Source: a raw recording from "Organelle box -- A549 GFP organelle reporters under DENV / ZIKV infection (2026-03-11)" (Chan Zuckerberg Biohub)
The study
Live A549 human lung adenocarcinoma cells, each well carrying one GFP-tagged organelle marker, were imaged in 3D every 6 hours on a spinning-disk confocal, either uninfected (two replicate wells) or infected with Dengue or Zika virus. With this marker there are 17 uninfected fields (wells A2, B2), 9 Dengue fields (C2) and 9 Zika fields (D2). Fields of one well may overlap and are not independent replicates.

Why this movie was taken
It is one uninfected control field, well B2, for comparison with the infected wells; it was not chosen for what it shows. Left panel: GFP-tagged LAMP1, a marker for lysosomes, as a maximum projection that may not span the whole cell depth, shown with gamma 0.7 and fixed contrast; the brightest parts can saturate. Right panel: label-free phase of the same field, one plane, reconstructed from brightfield. Scale 0.353 µm per pixel. Only 4 frames, at 0, 6, 12 and 18 h after the first frame; cells can move, divide or detach unseen in between. No correction for bleaching, drift or focus. No virus was added to this well.

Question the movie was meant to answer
Without infection, do the distribution and brightness of the LAMP1 signal, and the shape and number of cells, change over 18 h?

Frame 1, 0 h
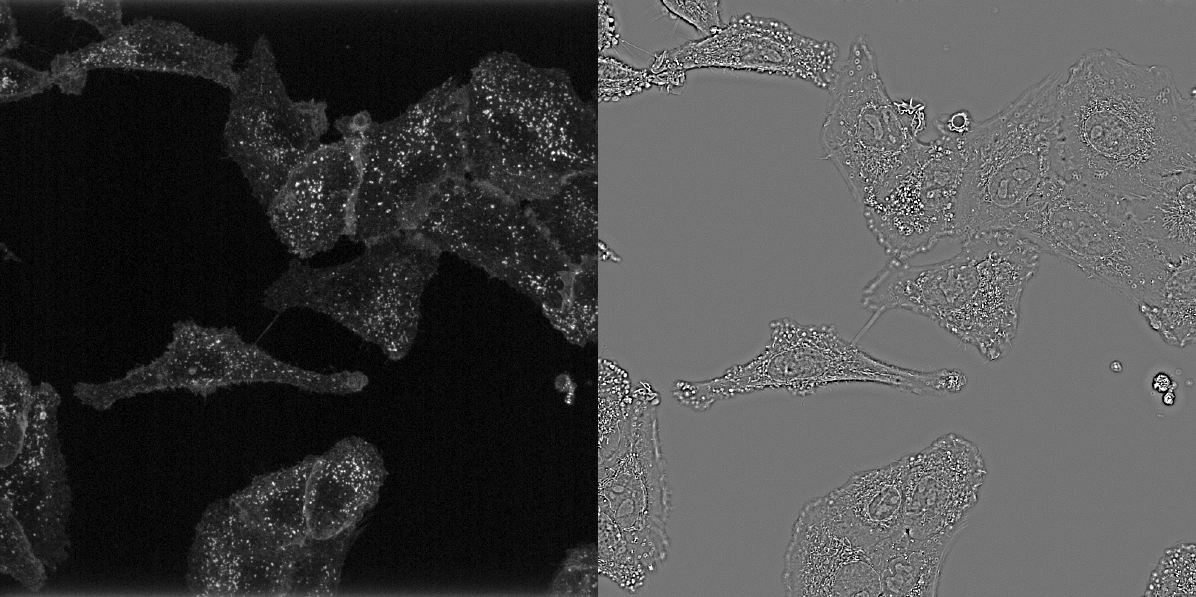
These A549 lung epithelial cells keep their degradative compartment as many separate lysosomes, marked here by GFP-tagged LAMP1, a heavily glycosylated protein of the lysosomal and late endosomal membrane. In mammalian cells generally, motors carry these organelles along microtubules, kinesins outward and dynein toward the cell centre, and their positions shift with nutrients, growth and stress. New LAMP1 reaches them from the Golgi, partly by way of the plasma membrane. With no virus in this well, the experiment asks how much lysosomes and cells change over 18 h on their own, the baseline for reading the Dengue and Zika wells.

At the start the cells look healthy and subconfluent: most are flat and spread, with intact nuclei and nucleoli in phase, joined in small epithelial islands beside open substrate. Their lysosomes are discrete puncta scattered through the cytoplasm, often denser on one side of the nucleus or in one lobe. A fainter LAMP1 haze outlines cell borders, probably a surface pool, strengthened where membranes overlap or stand upright in the projection. One spindle-shaped cell, probably migratory, is linked to a neighbour by a thin strand, perhaps a retraction fibre or the remnant of a division. A few small, rounded bodies are probably dead cells or fragments, so some loss precedes the series.

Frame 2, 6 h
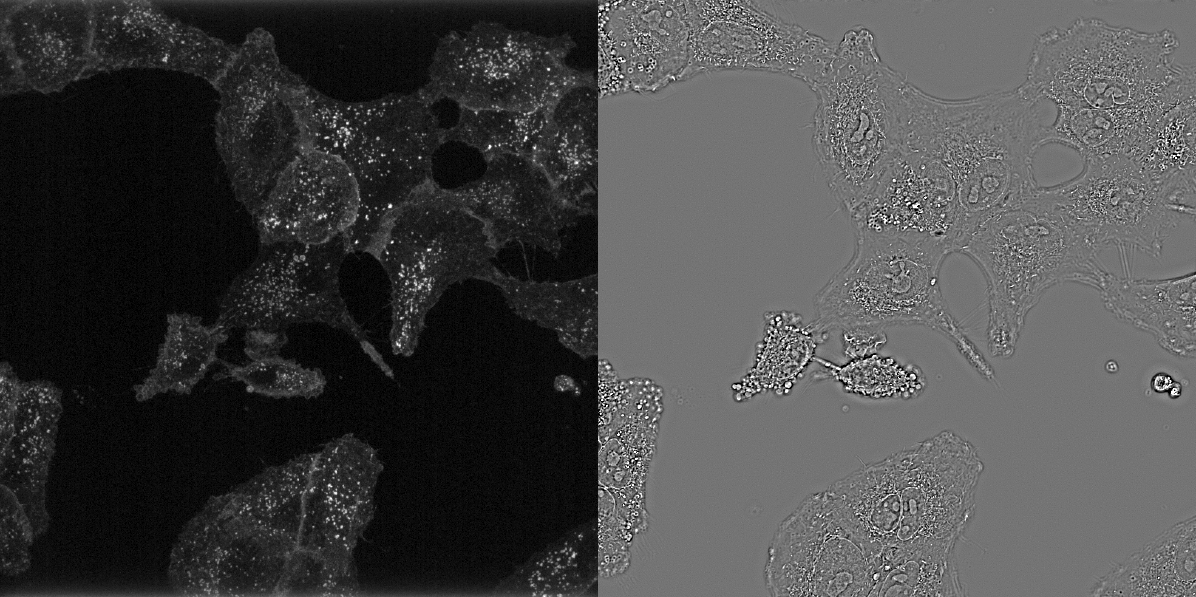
The uninfected cells are remodelling their island while their lysosomes stay discrete. Neighbours have pulled partly apart, opening rounded gaps up to about 240 µm², yet elsewhere cells have spread and joined: the narrow cells at the upper left now meet the island along a broad front, and cells cover about 45% of the field instead of 41%. This looks like ordinary motility and contractile tension rather than loss of the layer. The cell nearest the former spindle cell has shifted away and now has a narrow tail pointing to its earlier site, probably a retracting rear. Beside it, another cell has a tapered lobe packed with LAMP1 puncta, so lysosomes probably follow cell shape.

Where the spindle cell lay, two small, compact, phase-dense cells are joined by a thin bridge, with a smaller body alongside. They are probably its daughters after an unseen division, though cells arriving from elsewhere or a stressed, fragmenting cell cannot be excluded. At the upper right, two adjoining cells with small nuclei occupy ground where one cell with a large nucleus lay, perhaps a second division or a neighbour moving in. Fewer LAMP1 puncta are very bright than at 0 h, a modest dimming that bleaching or spreading could explain. The probable dead bodies persist, with no wave of death.

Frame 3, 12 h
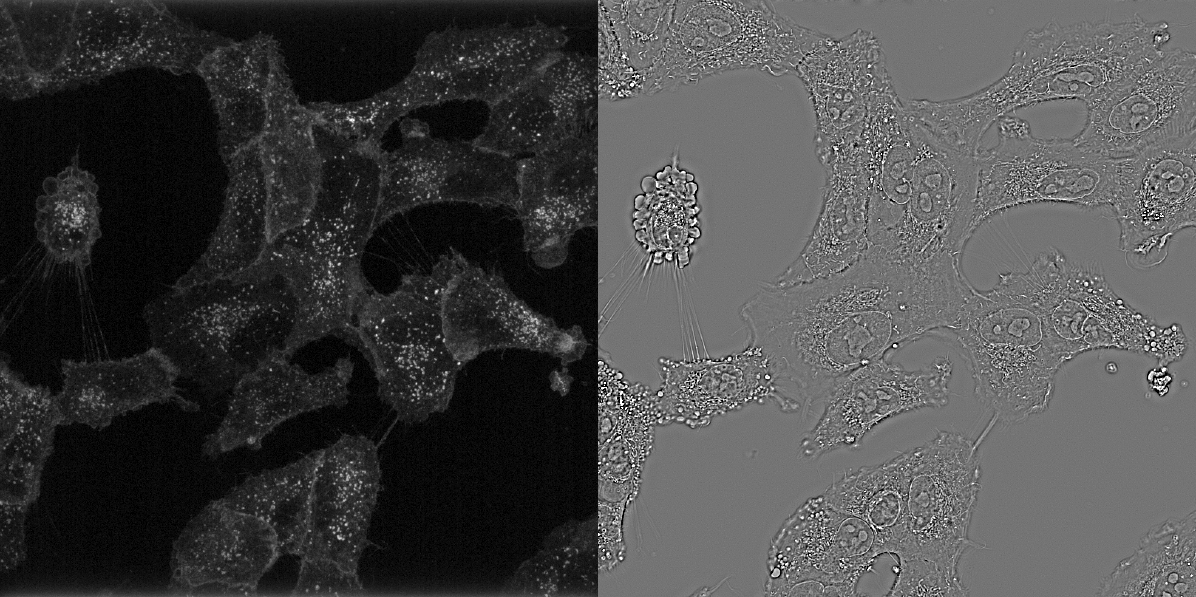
The cells exchange old contacts for new ones as they spread, and their lysosomes travel with them. The earlier rounded gaps have given way to broader openings. Fine strands span the largest, probably retraction fibres left where neighbours pulled apart. Yet cells now cover about 52% of the field, up from 45%, so the island opens locally without shrinking. LAMP1 puncta stay discrete, gathered beside nuclei or in one lobe. The brightest are about a fifth dimmer than at 6 h but no narrower, so they have lost brightness rather than become finer; bleaching or thinner cells could explain it.

Two flatter cells with visible nuclei now lie near the former compact pair. If they are that pair, they have separated and respread, which favours division over fragmentation, although identity is uncertain across six hours.

In formerly open substrate, a rounded cell covered in LAMP1-outlined blebs trails fibres about 35 µm long, mostly from one side, as if it had pulled back from a spread position. Its lysosomes crowd beside rounded nuclear outlines, which speaks against metaphase. It could be leaving mitosis, contracting or starting apoptosis; interphase cells losing adhesion also round up and leave retraction fibres (PMC10165398). Most other cells remain spread, so there is no general loss.

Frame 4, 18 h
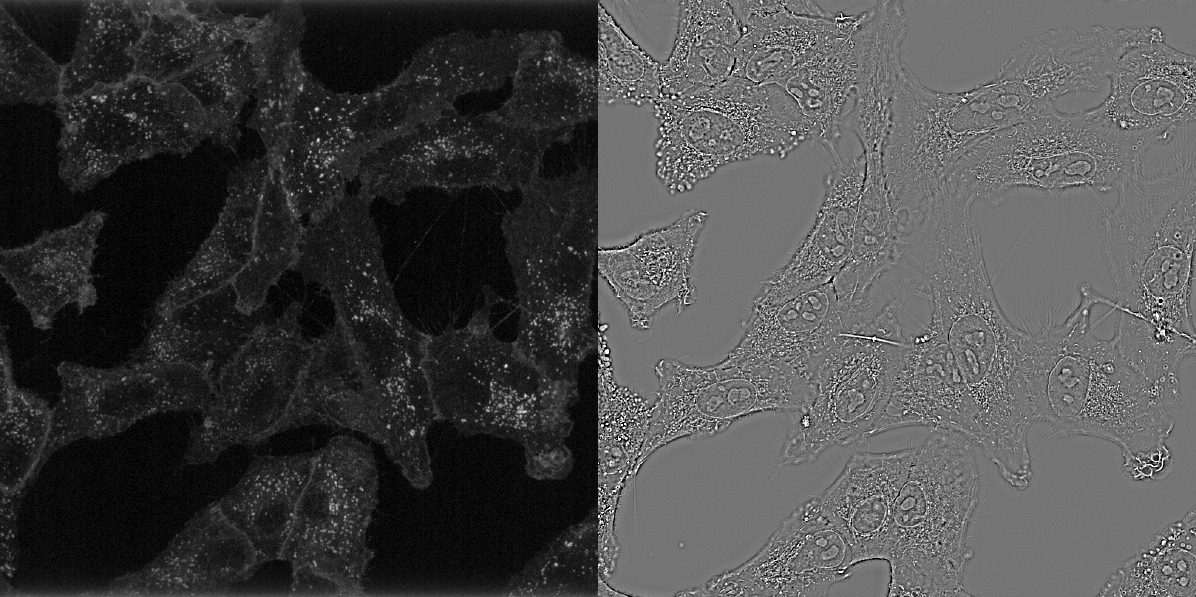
The uninfected cells are still rearranging and spreading rather than dispersing, and their lysosomes remain discrete. Cells have filled the space beside the former pair, and cells at the upper left have advanced onto bare substrate, so cover reaches about 61% of the field. The large opening toward the island's right side has not closed: an elongated cell now bounds its outer side, leaving an enclosed hole of about 2,200 µm² crossed by fine strands. Contacts open and re-form as cells migrate.

The rounded, blebbing cell is gone from its site, and a spread cell with an intact nucleus lies nearby. If it is the same cell, it has re-adhered, which argues against apoptosis, but detachment and arrival of a neighbour remain possible. No pair of daughters is evident there.

LAMP1 puncta form a dense cluster beside the nucleus in one lower-right cell but string along the body of its elongated neighbour, consistent with microtubule-based positioning that follows cell shape. The brightest puncta are now about a third dimmer than at 0 h, including in the lower group of cells that has stayed in place, so the fall is not only cell turnover; bleaching, thinner cells or less reporter per cell could cause it. There is no wave of death. Cells crossing the field edges make cell number a poor measure of growth.

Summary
Uninfected A549 cells moved, changed shape and remade contacts while their lysosomes stayed separate, LAMP1-positive puncta. In mammalian cells generally, microtubule motors position these organelles and starvation draws them toward the nucleus (PMC8938454). Here they gathered beside nuclei or along elongated bodies, though no transport was resolved.

At 0 h the cells formed spread islands beside a spindle-shaped cell. By 6 h rounded gaps had opened, the upper-left cells had joined the island along a broad front, and a compact, bridged pair lay where the spindle cell had been. By 12 h broader openings were crossed by fine fibres, two flatter cells lay near the pair's site, and a blebbing cell trailed long fibres. By 18 h cells had filled the space beside the former pair and advanced onto bare substrate, while a large opening persisted, now enclosed by cells; a spread cell lay near the blebbing cell's former site. Gaps opened and closed locally, but cell cover rose at every step, from about 41% to 61% of the field, probably through spreading, migration and proliferation, with one probable and perhaps a second division and no wave of death.

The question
Largely answered for this field. Lysosome distribution varies with cell shape and position in all four frames, without an evident shared shift toward nucleus or periphery. LAMP1 brightness declines: mean signal within cells falls by about 28% and the contrast of the brightest puncta by about a third over 18 h. The puncta do not narrow, and the phase image does not lose sharpness, so a strong focus loss is unlikely. Three other uninfected fields from both wells also dim, by about 14 to 25% in mean signal, so dimming belongs to the control baseline and should not be read as a viral effect by itself. Area times mean signal stays within about 10% of its starting value, so spreading and sharing of reporter among more cells could account for much of the fall in the mean; bleaching may add to it, and a maximum projection cannot separate them. Shape clearly changes, with spindle, compact, blebbing and elongated forms amid mostly flat cells. Recognisable nuclei rise from roughly 15 to more than 20, counted by eye, but division and entry across the field edge cannot be separated.

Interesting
First, a cell in the upper-middle cluster is crowded with phase-dense vesicles at 0 and 6 h, and no similarly crowded cell is evident there at 12 h. The vesicle-rich region is also LAMP1-bright at 0 h, but the match is weak at 6 h. They could be enlarged lysosomes, lipid droplets or lamellar-body-like organelles, which A549 cells form when ABCA3 is overexpressed (PMC7846596). Confidence is low. ABCA3, lipid and acidity stains could distinguish them.

Second, cells have moved over the probable dead bodies at the right. At 12 h the larger body is lobed and appears joined to a cell tip by a short strand. At 18 h the small body is still near its old site, now within the lower-right cell's outline, and a smaller granular clump lies where the larger one was. Airway epithelial cells can ingest apoptotic cells (PMC7448217), so engulfment is possible, but simple overgrowth looks the same here. The LAMP1-positive clump at that cell's tip lies about 27 µm away and has curled ridges, so it is more probably a ruffle. Confidence is low. Labelled apoptotic bodies and minute-scale 3D imaging would test uptake.

Third, the 6 h pair and the spindle cell have fewer very bright puncta than many neighbours, about 0.5 to 1 per 100 µm² against 2 to 3, although their total puncta density is similar and the adjacent cell is equally low. Dim lysosomes or low reporter level, rather than few lysosomes, might be inherited through division. Confidence is low. Lineage tracking with LysoTracker and total LAMP1 staining would test it.

